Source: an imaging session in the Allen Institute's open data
# A still image makes visual cortex flicker between two states, and leaves a faint negative behind

For an hour this mouse looked at stripes that stood motionless for about nine seconds at a time. Its primary visual cortex did not settle. About fifteen times a minute, most of the 3,853 recorded neurons dropped together out of steady activity into a quieter state that pulsed nearly four times a second. A second or two later they climbed back. A blank screen rarely produced this state, and it vanished during running.

Through all the switching, the column kept reporting which stripes were on the screen, although the cells that answered first faded and others took over. When the stripes changed, it carried a faint, rough negative of the old ones for more than ten seconds.

## The circuit and the task

Signals from the eye pass through the thalamus and enter primary visual cortex mainly in its middle layer, layer 4. From there they spread to the upper and deep layers. Most descriptions of this circuit rest on brief or moving stimuli. An early stage of the Allen Institute's change-detection training offers something rarer, an image that simply stays on.

The mouse was a male of nearly seven months whose excitatory and inhibitory neurons both made a fast calcium indicator, jGCaMP8s, tethered to ribosomes to keep it in the cell body. A two-photon microscope sampled eight planes, 44 to 313 µm down in one 400 µm wide column, 9.5 times a second. Here "deep cells" means the 1,435 neurons in the lowest three planes, from 237 µm downward, which need not lie in the anatomical deep layers.

A stationary striped pattern, or grating, turned by 90 degrees at unpredictable moments, 326 times in all, with no blank in between. A lick within about a second counted as a hit and earned water; 21 changes brought free water and are not scored. Each of the two orientations came in two versions, half a turn apart. These twins presumably differ in where their light and dark bars fall. Five minutes of grey screen preceded the task. Five more followed it, and then a short repeated film.

The mouse knew the rule but worked only part of the time. It caught 71% of changes between minutes 10 and 30, against about 8% expected from chance licking, and only 6% in the last twenty minutes. It ran for just 5% of the hour.

## The image brings on a second state

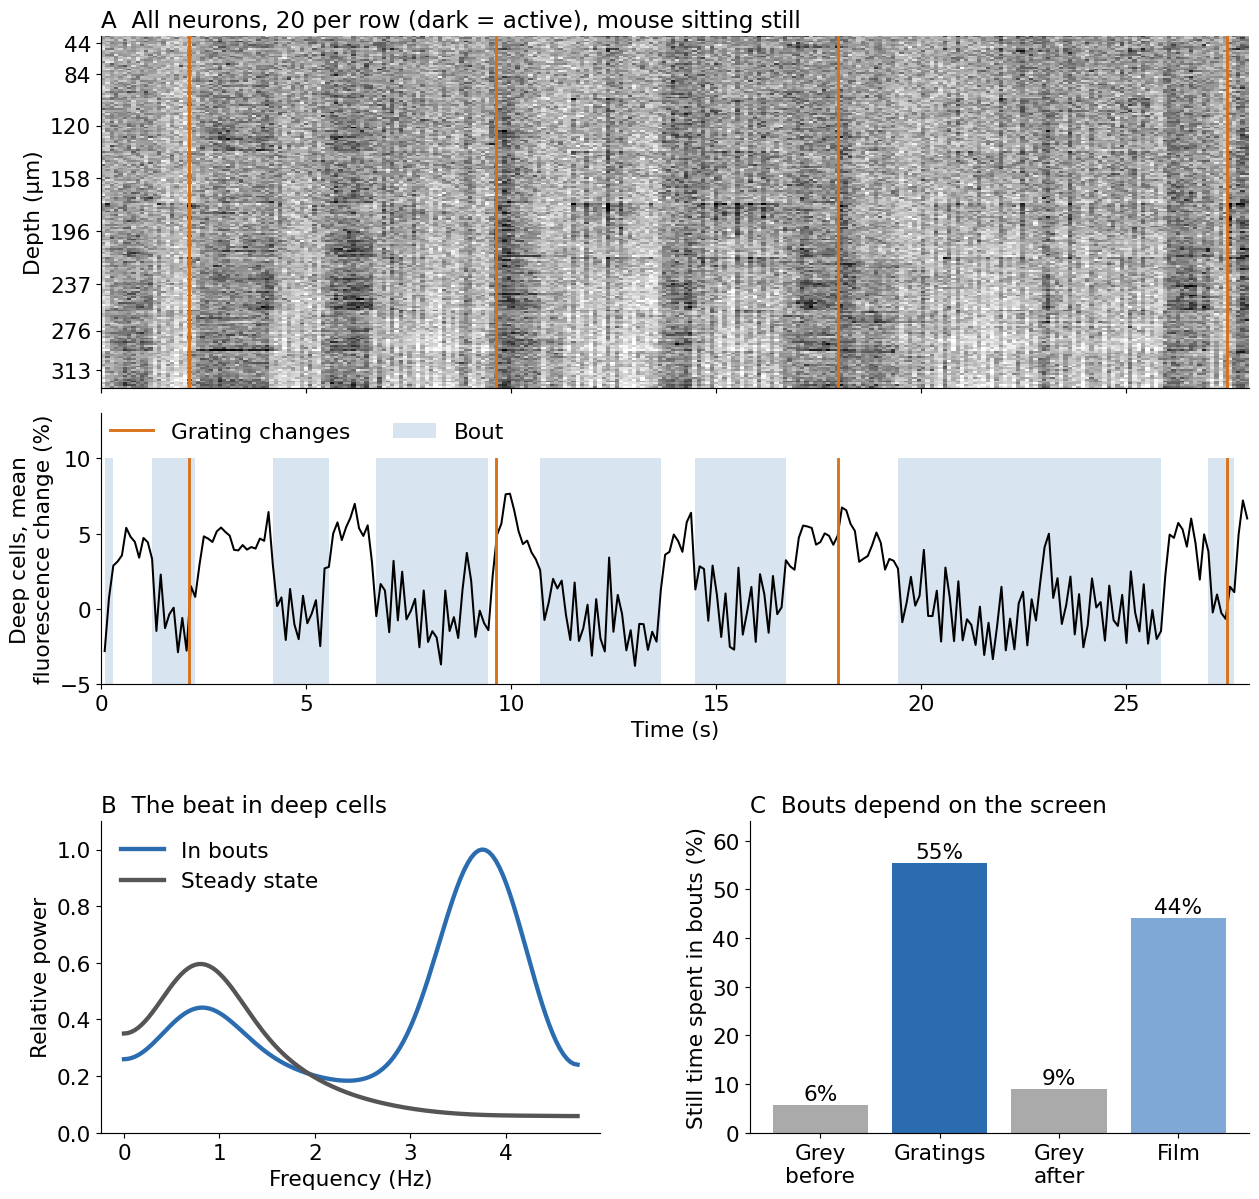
Average activity in the deep cells sat at one of two levels. At the upper level, called the steady state here, it was smooth. At the lower level it pulsed at about 3.8 Hz. These low, pulsing episodes, or bouts, occurred 929 times and filled 41% of the task. The median bout lasted 1.4 seconds, about five beats, and the longest about eight seconds. Two separate halves of the deep population agreed on the state 96% of the time.

Bouts depended on what was on the screen. Counting only moments without wheel movement or licking, they filled 55% of the time with a grating, against 6% on the grey screen before and 9% on the grey screen after. Tiredness does not explain the difference, because the share fell from 48% in the last five minutes of gratings to 7% in the first minute of grey. The film brought low-activity episodes back (44%), but without a sharp beat. The exact shares depend on how a bout is defined: judged by strong pulsing alone, they were 38% for gratings and 5% or less for grey.

The beat appears to be neural. Its timing across planes scanned at different instants fits a wave of 3 to 4 Hz, and not a faster heartbeat sampled too slowly. Cells rose and fell together, with essentially none in opposite phase, whereas tissue motion should brighten some cells and dim others.

Electrode studies have described such a rhythm. Senzai and colleagues (2019) found 3–6 Hz episodes in immobile mice, strongest in layer 4, and proposed them as a forerunner of the primate alpha rhythm. Einstein and colleagues (2017) showed that visual stimuli evoke 3–5 Hz oscillations that make cortical neurons less responsive. Nestvogel and McCormick (2022) tied the rhythm to the loop between thalamus and cortex. A plausible reading of this session is that sustained visual drive, in an animal sitting still, repeatedly tips that loop from continuous firing into bursts and pauses. Familiar stimuli also promote similar oscillations (Gao and colleagues, 2021), so training may have contributed.

## The beat starts in the middle, and the deep cells lose most

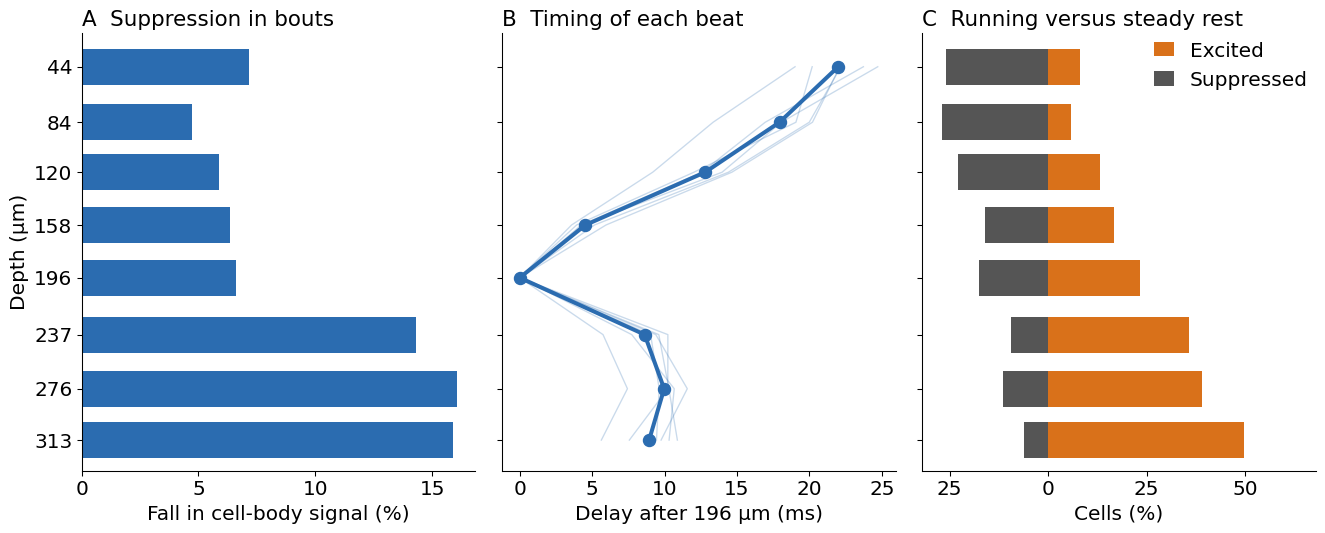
Bouts reached most of the column. They lowered activity in 83% of neurons, and 93% followed the beat. Some of that is shared background glow, but with all the light surrounding each cell subtracted both figures were still about two thirds.

The loss of activity had a sharp boundary (panel A). From 44 to 196 µm, cell bodies dimmed by 5–7%. From 237 µm down they dimmed by 14–16%. The step remained among cells of matched brightness, so it is not just a matter of signal quality.

Neurons at 196 µm led the beat (panel B). The deep cells followed 9–10 ms later, and the delay grew steadily upward to 22 ms in the top plane. Every ten-minute stretch gave this pattern, shown by the faint lines. The delays are averages over thousands of beats and rely on a correction for scanning order. However, each upper plane also lagged the lower plane scanned at the same instant, which needs no correction.

A real visual signal took a similar route. After a grating change, the first volley arrived earliest at 158–196 µm, was largest at 196 µm, and reached the top plane about 50 ms later. Only 2–4% of neurons were more active during bouts than outside them, and about 40% of these lay at 196 µm.

The beat therefore seems to enter where vision enters, as a thalamic source would predict. My guess is that the 196 µm plane samples the thalamic input layer, although that depth is shallower than expected for layer 4 and no anatomy confirms it. Cells there would be refreshed by each thalamic burst. Deep cells that normally fire continuously would lose most from the pauses.

## A change breaks the rhythm, and the rhythm returns

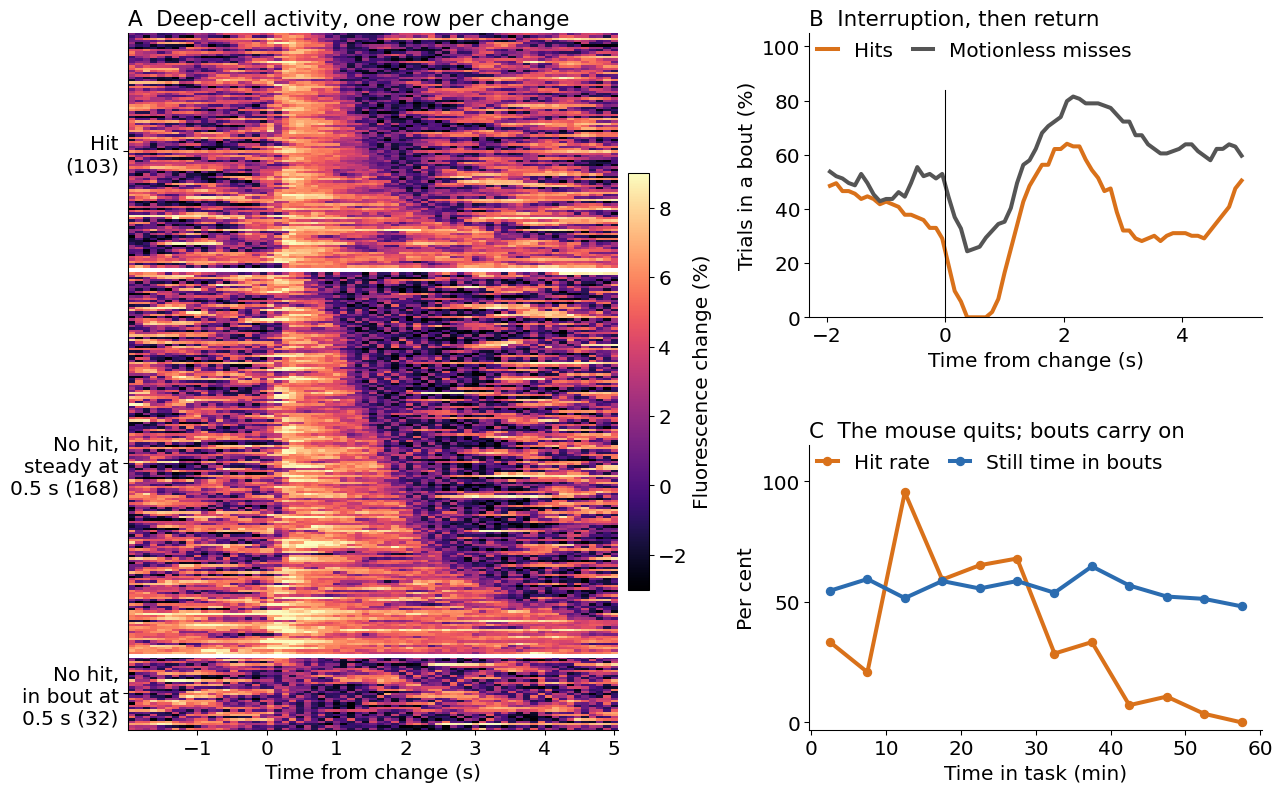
A new grating usually snapped the column into the steady state. The chance of being in a bout fell from 40% just before a change to 10% half a second after. It then overshot to 63% at about two seconds. The same sequence ran on misses in which the mouse did not stir, so it requires neither licking nor reward. Bouts also ended by themselves: two thirds of the endings between changes came without any wheel movement or lick.

One might expect a change that lands in a bout to go unseen. Across the hour the mouse did catch fewer of these, 27% against 39%. No deficit was detectable when it was working, however. On trials following a hit, it caught 26 of 30 changes that arrived during a bout and 56 of 73 that arrived in the steady state.

On all 103 hits the column was steady half a second after the change. None of the 32 changes that left it in a bout produced a hit, even though the cells identified the new grating on 31 of them. But nearly all 32 came when the mouse had already stopped responding, so only about four hits were to be expected. More tellingly, only 2 of 94 unprompted bursts of licking began during a bout, where chance predicts about 35. Yet licking that was already under way could continue: 46% of drinking licks 1.5–3 seconds after a rewarded change fell inside bouts.

Leaving the rhythm thus goes with starting an action, but this session cannot show which causes which. On hits the wheel twitched about 0.3 seconds after the change, early enough for movement itself to have ended the bout. A shared arousal signal that both steadies the thalamus and releases the lick would fit these facts.

Nor were bouts simply a sign of giving up (panel C). They filled 54% of still time between consecutive hits and 57% between consecutive misses. The beat kept its frequency all hour, though it grew by about half, or 30% after allowing for a gradual brightening of the cells.

## The picture persists, but the cells that carry it change

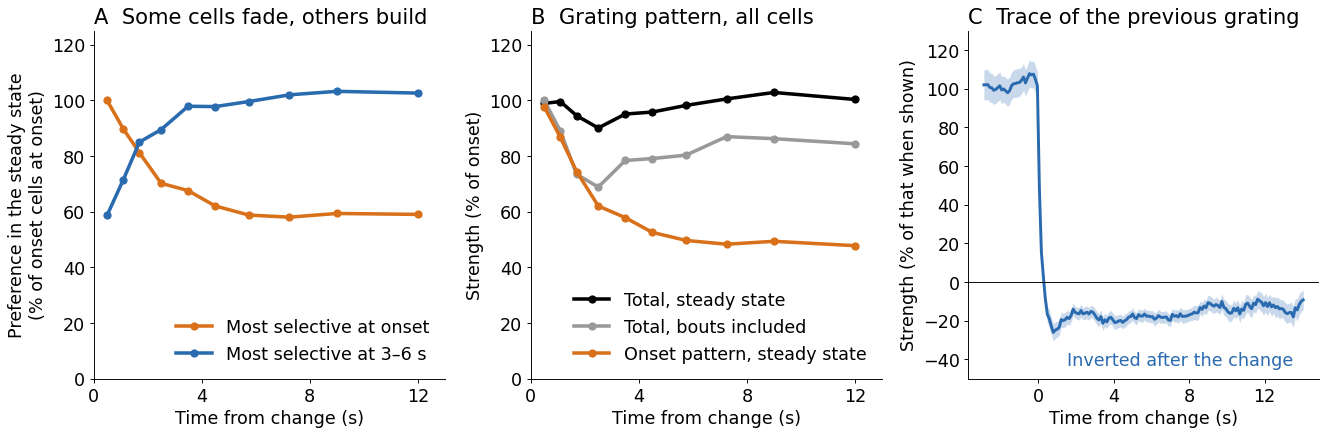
Three to six seconds into a presentation, 66% of neurons distinguished among the four gratings, against fewer than 0.1% with the labels shuffled. Nearly half of all neurons (48%) told a grating from its twin, so the column presumably held the position of the bars as well as their orientation.

Individual cells did adapt, even in a still mouse with its cortex in the steady state. The tenth of cells most selective at onset (0.2–0.8 seconds, just after a brief opening burst) lost about 40% of their preference within five seconds. The tenth most selective at 3–6 seconds started weaker and gained about 70% (panel A, drawn from trials not used to choose them).

Across all cells, these losses and gains balanced (panel B). In the steady state, the differences between the gratings' activity patterns were as large at 10–14 seconds as at onset, yet only about half of the onset pattern remained. With bouts included, the differences dipped to about 70% at two seconds, as the wave of bouts returned, and recovered to 84%. Bouts thus explain most of the fall in total strength, but not the handover between cells.

The patterns at onset and at five seconds correlated at only about 0.5, after allowing for noise. From five seconds on, the pattern was virtually fixed. It also kept its strength over the hour. Patterns from the first and last quarter hours correlated at 0.68, not far below the 0.74–0.81 found within either period.

Bouts shrank the pattern to about half its steady size without erasing it. A single tenth-of-a-second snapshot of all cells identified the grating on held-out trials 98% of the time in bouts and 99% in the steady state, where chance is 25%. The mouse therefore had not merely shut its eyes. A smaller readout would pay a price: 100 random cells scored 57% in bouts and 78% outside them.

The simplest mechanism is a passing input that signals change, followed by sustained input from retinal and thalamic cells that signal local light and dark, with the cortical state setting its gain. Small eye movements may also refresh the image. Lingering calcium does not explain the persistence, because the old pattern disappeared within 0.4 seconds of a change.

## The previous grating lingers as a negative

The old pattern did more than disappear. It partly reversed (panel C above). While the mouse viewed a grating of the other orientation, the cells' activity leaned toward the twin of the grating that had just gone. From one to six seconds after the change, this inverted trace had 18% of the strength of the real pattern. At 10–14 seconds it still had 14%. It pointed the inverted way after 83% of 318 changes.

The trace built up with exposure. It measured 13% after gratings that had lasted under 8 seconds and 26% after those lasting over 13. Even the grating from three presentations back, gone for about 20 seconds, left a 9% trace. The trace appeared in upper, middle and deep cells, although it was about twice as strong for one orientation as for the other. It was no exact copy: cell by cell, what the two orientations left behind correlated −0.55 and −0.30 with the original patterns, after allowing for noise.

A slowly drifting baseline could mimic such an effect. But the trace was present in fluorescence without any rolling baseline correction, and the grating still to come had no detectable influence (1%).

This resembles the neural side of a negative afterimage. Staring at bars is known to adjust the sensitivity of each patch of retina, so that the next scene is overlaid with their opposite. Retinal adaptation is my best guess for the source, though fatigue in the cortical cells that had just been active would look similar. Whether the mouse sees the afterimage is unknown. Either way, the trace shows that slow adaptation kept accumulating even after the response to the grating had levelled off.

## Much of the running effect is the absence of bouts

In 172 seconds of running during the task, the column never entered a bout. This changes the meaning of the usual comparison between running and rest. Measured against all still periods, running excited 44% of neurons and suppressed 5%, the familiar picture of a general boost. Measured against still periods in the steady state, it excited 24% and appeared to suppress 17%. About 60% of the average boost was simply the removal of bouts. Running strengthened the steady-state grating pattern by a further fifth and somewhat reshaped it.

The remaining boost grew with depth (panel C of the second figure). Running excited 9% of cells in the top three planes and 41% of deep cells. Apparent suppression ran the other way, 25% against 9%, but is less secure. Upper cells dimmed slowly, even nearly silent ones, and stayed dim after the run; judged by sharp calcium transients alone, only about 5% were suppressed. Changes in blood vessels, which can alter fluorescence during running (Yogesh and colleagues, 2025), may contribute.

Each cell's effect repeated well between early and late runs (correlation 0.82). It carried over only weakly to the few runs on the grey screen (0.37), in line with reports that running effects depend on visual context (Pakan and colleagues, 2016).

Running probably acts in two steps. The accompanying arousal holds the thalamus and cortex in their continuous mode; bouts had mostly ended a second before the wheel picked up speed. Running then favours particular cells, mostly deep ones, perhaps through the inhibitory neurons that locomotion is known to recruit. Runs here were short, typically just over a second, so these numbers describe starts and bursts more than sustained locomotion.

## One switch dominates what deep cells share

With the mouse still and the grating accounted for, pairs of deep cells fluctuated together with an average correlation of 0.14 over half-second intervals. Accounting for the state cut this to 0.05. Background glow inflates both values, which were 0.05 and 0.01 with the surrounding light subtracted. Either way, about two thirds of the shared variability was this single switch. The coupling barely weakened with distance, from 0.145 for near neighbours to 0.13 for cells more than 300 µm apart, as expected from an input that reaches the whole column at once.

Beneath the switch lay small, scattered groups, whose members correlated at about 0.3 in stretches of the recording not used to find them. The largest had about 20 cells, mostly deep, that were excited by running and cared little about the grating. Two others of similar size spanned several depths and preferred one orientation in either of its versions. Members typically lay about 200 µm apart. Such groups may reflect preferential connections among similar neurons, but shared responses to unrecorded eye or body movements could also produce them.

## What this session adds

In this one mouse, three familiar measurements of visual cortex depended heavily on time spent in a rhythmic state: the dip in overall response after onset, the boost from running, and the correlation between neurons. The picture itself survived both that state and the fading of the cells that first reported it, together with a rough negative of the pictures before it.

The thalamus was not recorded, no measurements of the pupil or eye position were available, and excitatory and inhibitory cells could not be told apart. The mechanisms offered here are therefore inferences. Whether the rhythm grows with training, and whether it persists once the gratings begin to flash in later stages, are questions for this animal's other sessions.

